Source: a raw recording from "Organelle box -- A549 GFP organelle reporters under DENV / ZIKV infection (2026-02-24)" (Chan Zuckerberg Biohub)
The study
Live A549 human lung adenocarcinoma cells, each well carrying one GFP-tagged organelle marker, were imaged in 3D every 6 h on a spinning-disk confocal, either uninfected (two replicate wells) or infected with Dengue or Zika virus. The collection allows organelles to be compared across these conditions.

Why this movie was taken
It is one field of an uninfected control well (B6), one of 17 control fields with this marker; 9 Dengue and 9 Zika fields are the comparison. It was not chosen for any event. Left panel: GFP-tagged PEX3, a peroxisome marker, as a maximum projection that may not span the cells' whole depth, reduced in size, gamma 0.7, fixed contrast; the brightest parts can saturate. Right panel: label-free phase of the same field, one plane. Scale 0.352 µm per pixel. There are only 4 frames, at 0, 6, 12 and 18 h after the first frame; filming began a few hours after virus was added to the infected wells. Cells can move, divide or detach unseen between frames. There is no nuclear or infection channel, and no correction for bleaching, drift or focus.

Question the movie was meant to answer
Without virus, what do the number, brightness and distribution of PEX3-GFP spots, and the cells' shape, density and position, look like over 18 h, and does any of this change?

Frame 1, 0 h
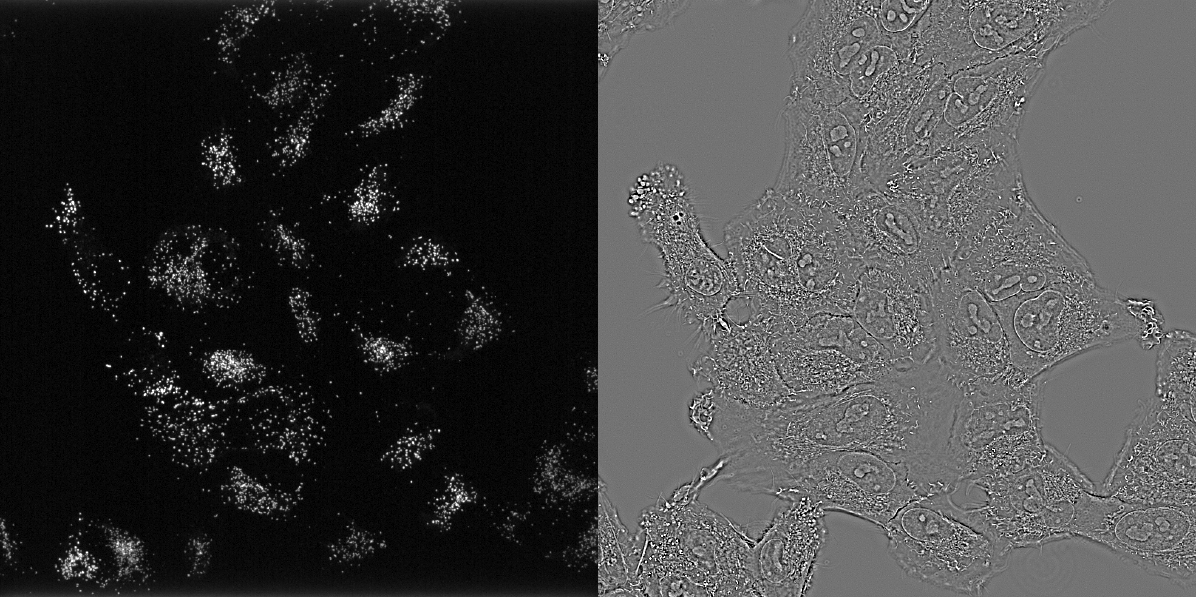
These A549 cells form a flat epithelial island, and each carries many peroxisomes, single-membrane organelles that shorten very-long-chain fatty acids, help make ether lipids and break down hydrogen peroxide. PEX3 sits in the peroxisomal membrane, where it docks PEX19 as it delivers newly made membrane proteins, so PEX3-GFP marks the organelles themselves rather than their enzyme activity. In mammalian cells peroxisomes arise by growth and fission and by new formation, are removed by pexophagy, and are moved along microtubules by kinesin and dynein (PMC5888202). They also host the antiviral adaptor MAVS. In other work flavivirus infection lowers peroxisome number; viral capsid proteins bind PEX19, but for Zika capsid the loss did not depend mainly on that binding (PMC8874546). This uninfected well shows how much the population varies without virus.

The cells now look healthy and interphase: they are spread and touching, with clear nuclei, prominent nucleoli and no obvious mitotic rounding, while open substrate leaves the island room to expand. PEX3-GFP is almost entirely in separate puncta with little diffuse haze, as expected if it is well targeted to membranes. Most cells gather their peroxisomes beside the nucleus, probably near the microtubule-organizing centre, but one large, flat cell spreads them loosely on both sides of its nucleus. Another, centre-left, packs them between dark gaps that match at least two nuclei, so it is probably already binucleate. An elongated edge cell carries bright peroxisomes into its granular, blebbed outer end, perhaps a retracting or stressed region.

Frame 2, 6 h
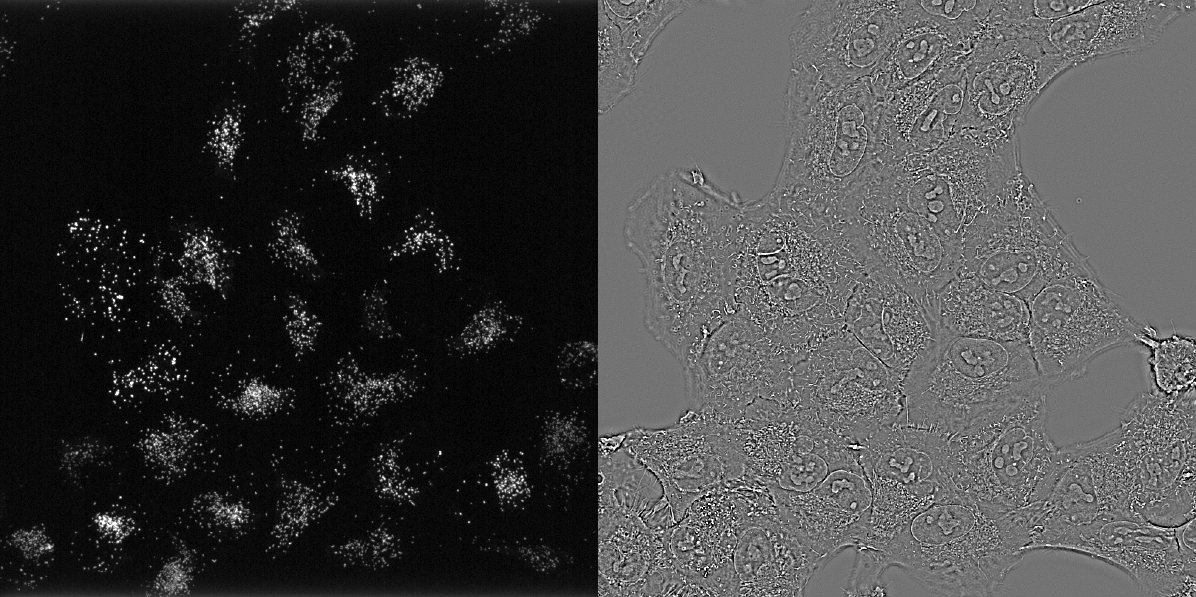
The island is still spreading and knitting together without virus, and its cells now cover nearly 80% of the field, up from about 70%. The elongated edge cell appears to have become a broad, flat cell with a smooth lamella. Its place is now held by a spread cell with similarly bright PEX3-GFP spots scattered through its body, so the earlier blebbed end was probably a transient motile or retracting state rather than lasting stress. The island has also joined the lower-left cells, closing the open substrate between them, probably by crawling and spreading. Division may have added cells, but none was caught.

Peroxisomes rearrange as cells change shape. The loose array that flanked one large nucleus is gone and nearby cells hold somewhat tighter groups, though 6 h gaps leave identities uncertain. This is a local change: across the field, half the PEX3-GFP still lies in about a tenth of the cell-covered area. The centre-left cell keeps its peroxisomes in lobes around several closely packed nuclei. PEX3-GFP remains punctate, with no population-wide loss. Two dim cells, one central and one at the lower left, have spots about half as bright as the rest, suggesting that expression or peroxisome content varies naturally. A compact cell at the right edge may be rounding for mitosis or loosely attached.

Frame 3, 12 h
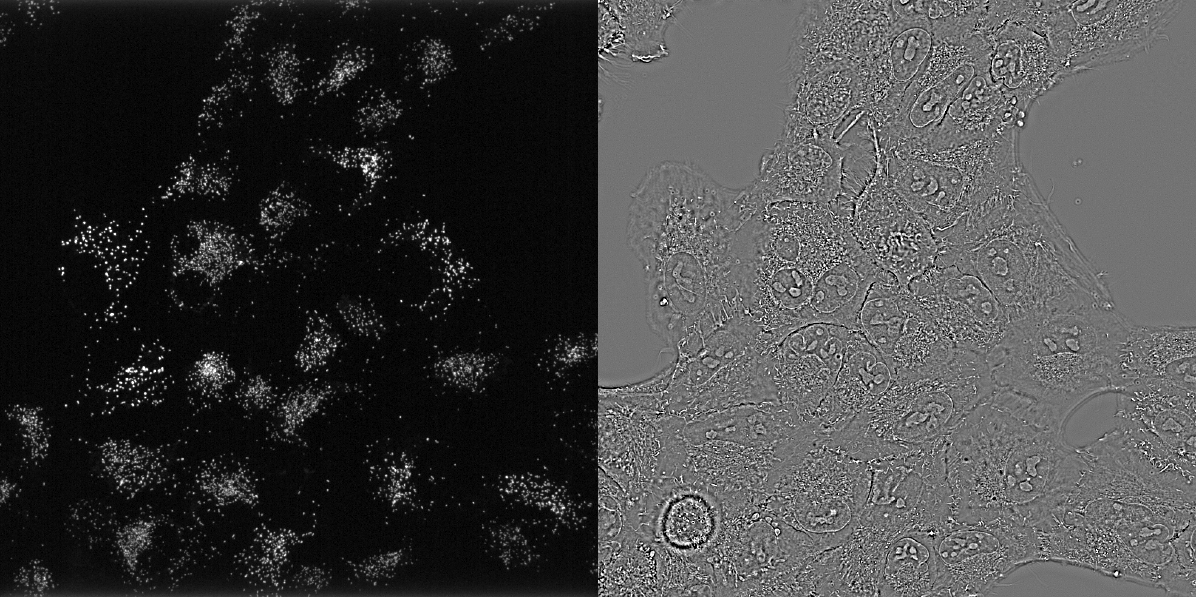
Division is now adding cells as the island spreads. In its upper part, the place of a single large nucleus is taken by two neighbouring nuclei with mottled chromatin and no prominent nucleoli, probably daughters that have just left mitosis. Beside them a narrow gap has opened in the sheet, crossed by fine fibres that look like retraction fibres, as when a rounding cell pulls away from its neighbours. Below the gap, a nucleus has lost its clear rim and nucleoli and shows coarse dark and bright threads, perhaps condensing chromosomes in early mitosis. A new spherical cell low on the left is most likely rounding for mitosis, though no chromosomes are visible. Its peroxisomes are dispersed and less than half as bright as the field's; it may partly rise out of the projected depth, or be the dim lower-left cell seen at 6 h.

On the right, cells have bridged the bay, shrinking the enclosed gap from about 650 to 140 µm². Flat, PEX3-positive cells occupy the place of the compact edge cell, so it probably spread or divided rather than died.

Peroxisomes follow each cell's shape. Near the right free edge, a short cluster has lengthened into an arc around the edge-facing side of the nucleus. In the left edge cell, bright spots gather mainly ahead of the nucleus, toward its lamella, perhaps drawn by microtubule repositioning. The centre-left lobes have merged into one mass lying among three round nuclei, supporting a multinucleate cell over packed neighbours. The bright-spotted cells remain bright, so this difference persists for hours, and PEX3-GFP stays punctate with no general loss.

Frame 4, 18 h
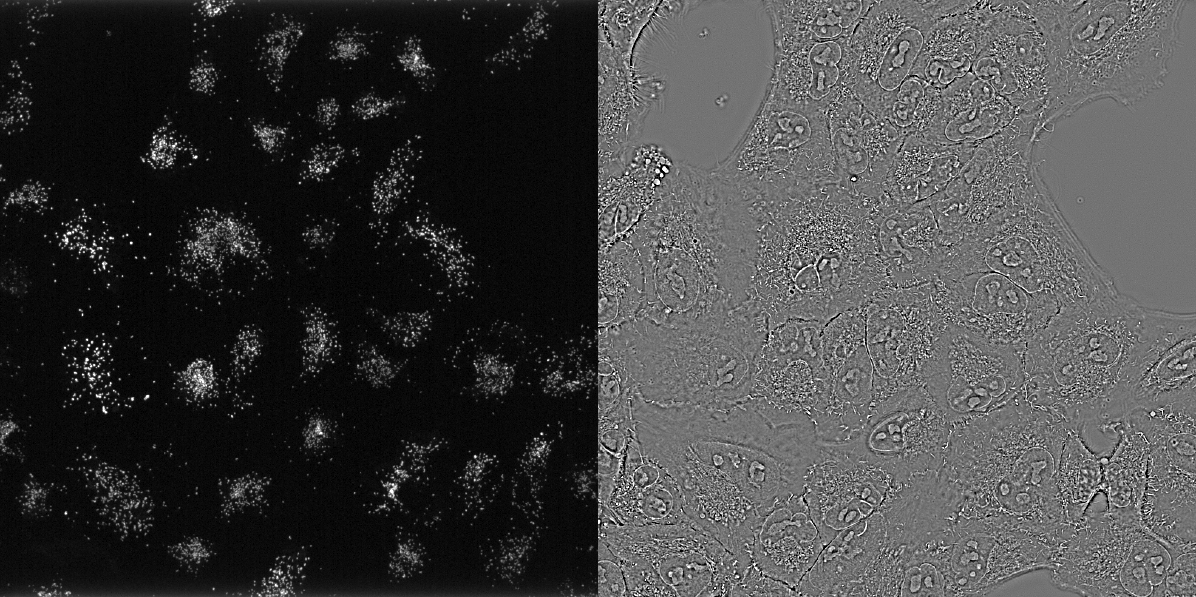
The uninfected island is now close to a continuous sheet, covering about 90% of the field, and division has contributed. At the lower right, two compact cells lie mirror-like across a shared border, with small mottled nuclei lacking prominent nucleoli and a bright round body at one end of the border, perhaps a midbody. They are most likely fresh daughters, and both carry peroxisomes, so the population has been shared between them. In the upper part, the gap seen at 12 h has closed, and the nuclei there again have clear nucleoli, as expected of cells that have returned to interphase. The round cell is gone. A flat neighbour, recognizable by its nucleus and peroxisome cluster, has moved toward its place, so its fate is open; two small adjacent nuclei nearby could be its daughters.

Cells have met the former left edge, enclosing part of the open substrate, and the small right-hand gap has nearly closed. Smooth, concave margins around the larger gaps suggest actin under tension. Beside the left gap, refractile vesicles or blebs cap the end of an elongated cell that has arrived from the left, much like the edge cell at 0 h, so this probably marks a motile or retracting end rather than damage to the sheet.

In the centre-left, peroxisomes have opened from a dense mass into a broad cap over the clustered nuclei of the probable multinucleate cell. The two bright-spotted cells keep their phenotype while their peroxisomes redistribute. Their spots are about twice as bright as the field's but no wider at this resolution, which points to more PEX3-GFP per spot rather than visibly larger organelles. PEX3-GFP remains punctate throughout. Typical spots are about a fifth dimmer than at 0 h, a modest drift that bleaching or new, dimmer cells could explain.

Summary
A549 cells hold many separate peroxisomes, whose distribution depends on microtubule transport and cell shape and whose number depends on biogenesis, fission and pexophagy. PEX3-GFP marks their membranes, not their enzyme activity. At 0 h the uninfected cells form a flat island with open substrate around it. Most gather peroxisomes beside the nucleus, one large cell spreads them on both sides of its nucleus, and a centre-left cell already appears binucleate. By 6 h an elongated, blebbed edge cell has apparently become broad and flat, and neighbours have joined the island from the lower left. By 12 h cells bridge the right-hand bay, a spherical cell is probably in mitosis, and two mottled nuclei beside a new fibre-crossed gap are probably fresh daughters. By 18 h the island is nearly a continuous sheet, that gap has closed, and a mirror-like pair at the lower right has very likely just divided, with peroxisomes in both cells. Spreading, migration and division fill the space, while peroxisomes rearrange and remain punctate throughout.

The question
Largely answered for this field. Peroxisomes remain discrete spots at every time. Detectable spots rise from about 1,570 to 2,000 while cells spread from about 70% to 90% of the field, so spots per covered area end where they began. Nuclei counted by eye rise from about 30 to nearly 50, through division and migration into the field. Typical spot brightness falls by about a fifth over 18 h; three other control fields fall by about 7 to 18%, so modest dimming belongs to the baseline and may reflect bleaching or more dim cells. Single cells loosen or tighten their peroxisomes, but the population does not: half of the PEX3-GFP lies in about a tenth of the cell-covered area at all four times. Spot brightness differs strongly between cells. Cells stay mostly flat and healthy. Spots per cell were not counted, and dense clusters, saturation and uncertain depth coverage could hide modest changes. One field cannot define the whole control range.

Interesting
1. Two neighbouring cells at the left keep spots about 1.6 to 2.3 times as bright as the field's from 6 to 18 h, and cells in the same places at 0 h already have bright spots. Isolated spots are no wider than elsewhere, at about the resolution limit, so more PEX3-GFP per organelle is likelier than large organelles; tight clusters remain possible. The cells could be related. Persistence is fairly sure; the cause is not. Frequent imaging for lineage, PMP70 and catalase staining, and super-resolution or electron microscopy would separate these.

2. A centre-left cell appears to contain two or more nuclei from 0 h, with its peroxisomes packed between them at 0 to 12 h and capping them at 18 h. Failed cytokinesis or fusion could leave several centrosomes organizing one population. Confidence is moderate because overlapping cells remain possible. Membrane, DNA and centrosome labels would test it.

3. The upper bright-spotted cell keeps peroxisomes mainly on one side of its nucleus at 12 and 18 h, even as neighbours reach its former free edge. Polarity may outlast the edge. Confidence is low, with one cell and two time points. Centrosome imaging and nocodazole during gap closure would test microtubule control.

